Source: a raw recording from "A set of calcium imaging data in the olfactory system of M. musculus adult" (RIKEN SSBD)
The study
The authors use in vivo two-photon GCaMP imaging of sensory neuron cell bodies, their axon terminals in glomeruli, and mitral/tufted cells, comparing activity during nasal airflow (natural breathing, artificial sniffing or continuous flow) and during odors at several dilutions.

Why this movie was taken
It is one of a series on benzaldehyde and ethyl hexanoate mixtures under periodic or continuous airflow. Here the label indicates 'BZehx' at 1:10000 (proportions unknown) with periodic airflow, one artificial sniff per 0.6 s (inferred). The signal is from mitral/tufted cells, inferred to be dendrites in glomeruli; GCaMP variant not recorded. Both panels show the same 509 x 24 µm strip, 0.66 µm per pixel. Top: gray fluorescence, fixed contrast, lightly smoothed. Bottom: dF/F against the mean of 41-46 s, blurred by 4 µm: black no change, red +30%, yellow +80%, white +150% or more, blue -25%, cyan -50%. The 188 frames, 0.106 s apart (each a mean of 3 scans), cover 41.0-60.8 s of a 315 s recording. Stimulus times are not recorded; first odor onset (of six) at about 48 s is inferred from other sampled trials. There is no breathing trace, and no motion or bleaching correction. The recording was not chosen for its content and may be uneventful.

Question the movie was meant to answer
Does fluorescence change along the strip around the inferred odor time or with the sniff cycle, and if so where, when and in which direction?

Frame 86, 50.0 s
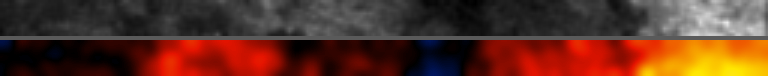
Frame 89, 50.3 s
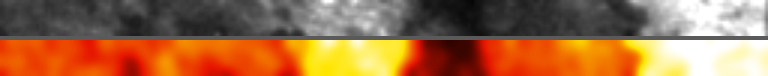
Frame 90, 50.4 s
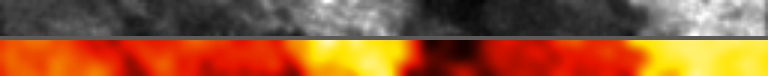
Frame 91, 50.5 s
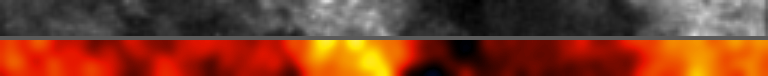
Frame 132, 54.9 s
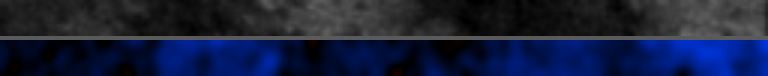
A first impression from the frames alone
The narrow zone goes the opposite way: held down during the odor burst, raised afterwards. Seen: at 50.0 s this zone sits at or below average while its neighbours rise. At 50.5 s and more clearly at 51.2 s part of it is below average, with a sharp oblique border against the still-active mid-strip tuft. By 51.7 s it has turned slightly above average, just as the tissue beside the end glomerulus and the patch beyond the tuft go below. It is above average in many sampled frames from 51.7 to 57.9 s (clearest at 54.6-57.3 s), though not at the 54.9 s trough. The notes treat it only as a weak responder. Inference: it may hold dendrites or cells inhibited by the mixture through periglomerular or short-axon cells, which rebound or are disinhibited when neighbouring glomeruli are suppressed. Light scattered from the bright tuft could hide a larger inhibition. The change is small and the displayed frames sample only some sniff phases, so a phase effect must be excluded.

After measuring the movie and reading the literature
Small odor-silent spot dims in one trial
In a strip of mouse olfactory bulb where nearly everything brightened during an odor, one small spot that pulsed with each sniff did not brighten overall in three recordings and clearly dimmed in only one of them, and the later brightening first reported is mostly a contrast with neighbors that dimmed.

What could not be tested comes first. Each file holds one of six odor presentations, all three movies show the same strip, and there is no drug, sensory-axon or static reference channel. The count is small: the fall is clear in 1 of 3 movies, and the movie in which it was claimed is not that one.

The zone is not uniform. It holds a small tuft-like structure in its lower half and a nearly black gap. The structure swings about ±5.5% with each artificial sniff, so single frames above or below average say little.

In the main movie the odor brightens the neighbors by 37-38% and the end glomerulus by about 100%. The zone as a whole is not held down: it rises about 10%. The tuft core is flat on average (+1.4%), with its first odor cycle the highest of 30 and its second lower than 28 of 29 others. A hidden fall is suggested because the core brightens less than the darker tissue around it, but only 7 of 15 shifted regions support this beyond the pre-odor range, and the size depends on the reference.

Movie 12, also with periodic airflow, is much clearer. The core falls -3.2% then -8.4% against its sniff-matched baseline. Its sniff peak-to-peak and its contrast with the surround are below all 28 other cycles in both odor cycles, in 15 of 15 shifted regions for the two-cycle contrast. The fall holds without any surround correction, more weakly (z -3.2). Lateral movement was at most 0.1 px; a small focus shift is not excluded. With continuous airflow (movie 11) there is no dip (0 of 15 regions), but there is also no sniff rhythm to lose, and one trial cannot separate that from chance.

The claimed later rise mostly fails. The zone is +0.8% for three cycles in the main movie, then back to baseline, with 53% of frames above zero versus 54% before; movie 12 shows none. The core alone stays 1.3% and 2.1% high in main and movie 11, but 0.2% in movie 12. The visible contrast comes from neighbors that drop 5.6-7.2% after responding in the periodic movies.

Best reading, as inference: a structure that the odor does not excite, whose sniff-linked signal was reduced in one trial. Inhibition from active neighbors is one cause, reduced sensory drive another; neither was tested. Suppressed M/T glomeruli among excited ones are already described (PMC11908152; PMC8578712), so only this instance is new. The likely source paper was not available. The next test is the remaining five presentations of each recording.

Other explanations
1. Non-responder plus stray light, no inhibition. Fits main and movie 11 as well as inhibition does; does not fit movie 12, where the core falls below baseline without any correction (z -3.2). About 0.5 for main, 0.15 for movie 12.
2. Sniff-phase sampling by the first reader. The structure swings about ±5.5% every 0.6 s, so single frames mislead. Explains most of 'raised afterwards'; not the cycle averages of movie 12.
3. Less sensory drive (mixture acting on receptor neurons, or presynaptic inhibition). Not separable here from M/T inhibition; about 0.25.
4. Movement or focus. Lateral shift at most 0.15 px in main and 0.1 px in movie 12 during the burst. In movie 11 it is 0.25-0.35 px but stays afterwards, so it is drift. The pattern correlation of the zone drops during the odor in all three (0.97-0.98 versus at least 0.995 before), as expected from neighboring light but also compatible with a small z shift; it recovers at once. z movement is not excluded.
5. Slow drift for the later rise: small tuft already +0.7 to +1.0% before the odor in main.
6. Periodic versus continuous difference: no sniff rhythm to lose (0.3% versus 5.5-5.9%), a different odor pulse, or chance. One trial each cannot separate these.

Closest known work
PMC11908152 (passages opened): nearest opened. Two-photon imaging of M/T glomeruli in awake mice; subsets are suppressed, and suppression grows with excitation elsewhere. Same: suppressed M/T glomerulus among excited ones. Differs: no airflow contrast, many glomeruli. 
PMC8578712 (passages opened): suppressed M/T tuft calcium responses in the same view as excited ones; abolished by APV+NBQX, persisting with a GABA-B blocker. Same sign and site; differs in odor and drugs.
PMC6597857 (passages opened): artificial inhalation; suppression rare (9% of MC-odor, 2% of sTC-odor pairs), its detection depends on baseline activity, and it is more prevalent at 2 Hz artificial inhalation. Relevant to the absent dip under continuous flow.
PMC6474342, Economo et al. 2016 (tried, not in the open collection; known only by citation): by its title probably the closest known result.
PMC4219419 (passages opened) and PMC7378796 (passages opened): background on lateral inhibition and sniff-locking.
Left as new: only this instance, an odor-related reduction of a sniff-locked signal in one small structure in one trial; no new principle.

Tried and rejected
Whole-zone averaging hides the core (rises about 10% in main, 5% in movie 12, 7.5% in movie 11). Gray percentages are inflated by a display offset (gap about +80% in linearised gray versus about +11% in dF/F), so gray is used only for absolute contrast. A sniff model in movie 11 fits nothing (R2 0.02).
Could the processing have made it? Averaging 3 scans and sampling each 0.106 s can blur a sniff but not create a fall over two whole cycles. The 4 µm blur and stray light push the core upward, so they hide a fall rather than make one. Subtracting a surround can create a dip if stray light differs between places; that affects main, not the uncorrected fall in movie 12. Gray clipped at zero is 0.6-0.7% of zone pixels; clipping would understate the gap's rise. Excerpting limits each recording to one of six presentations.

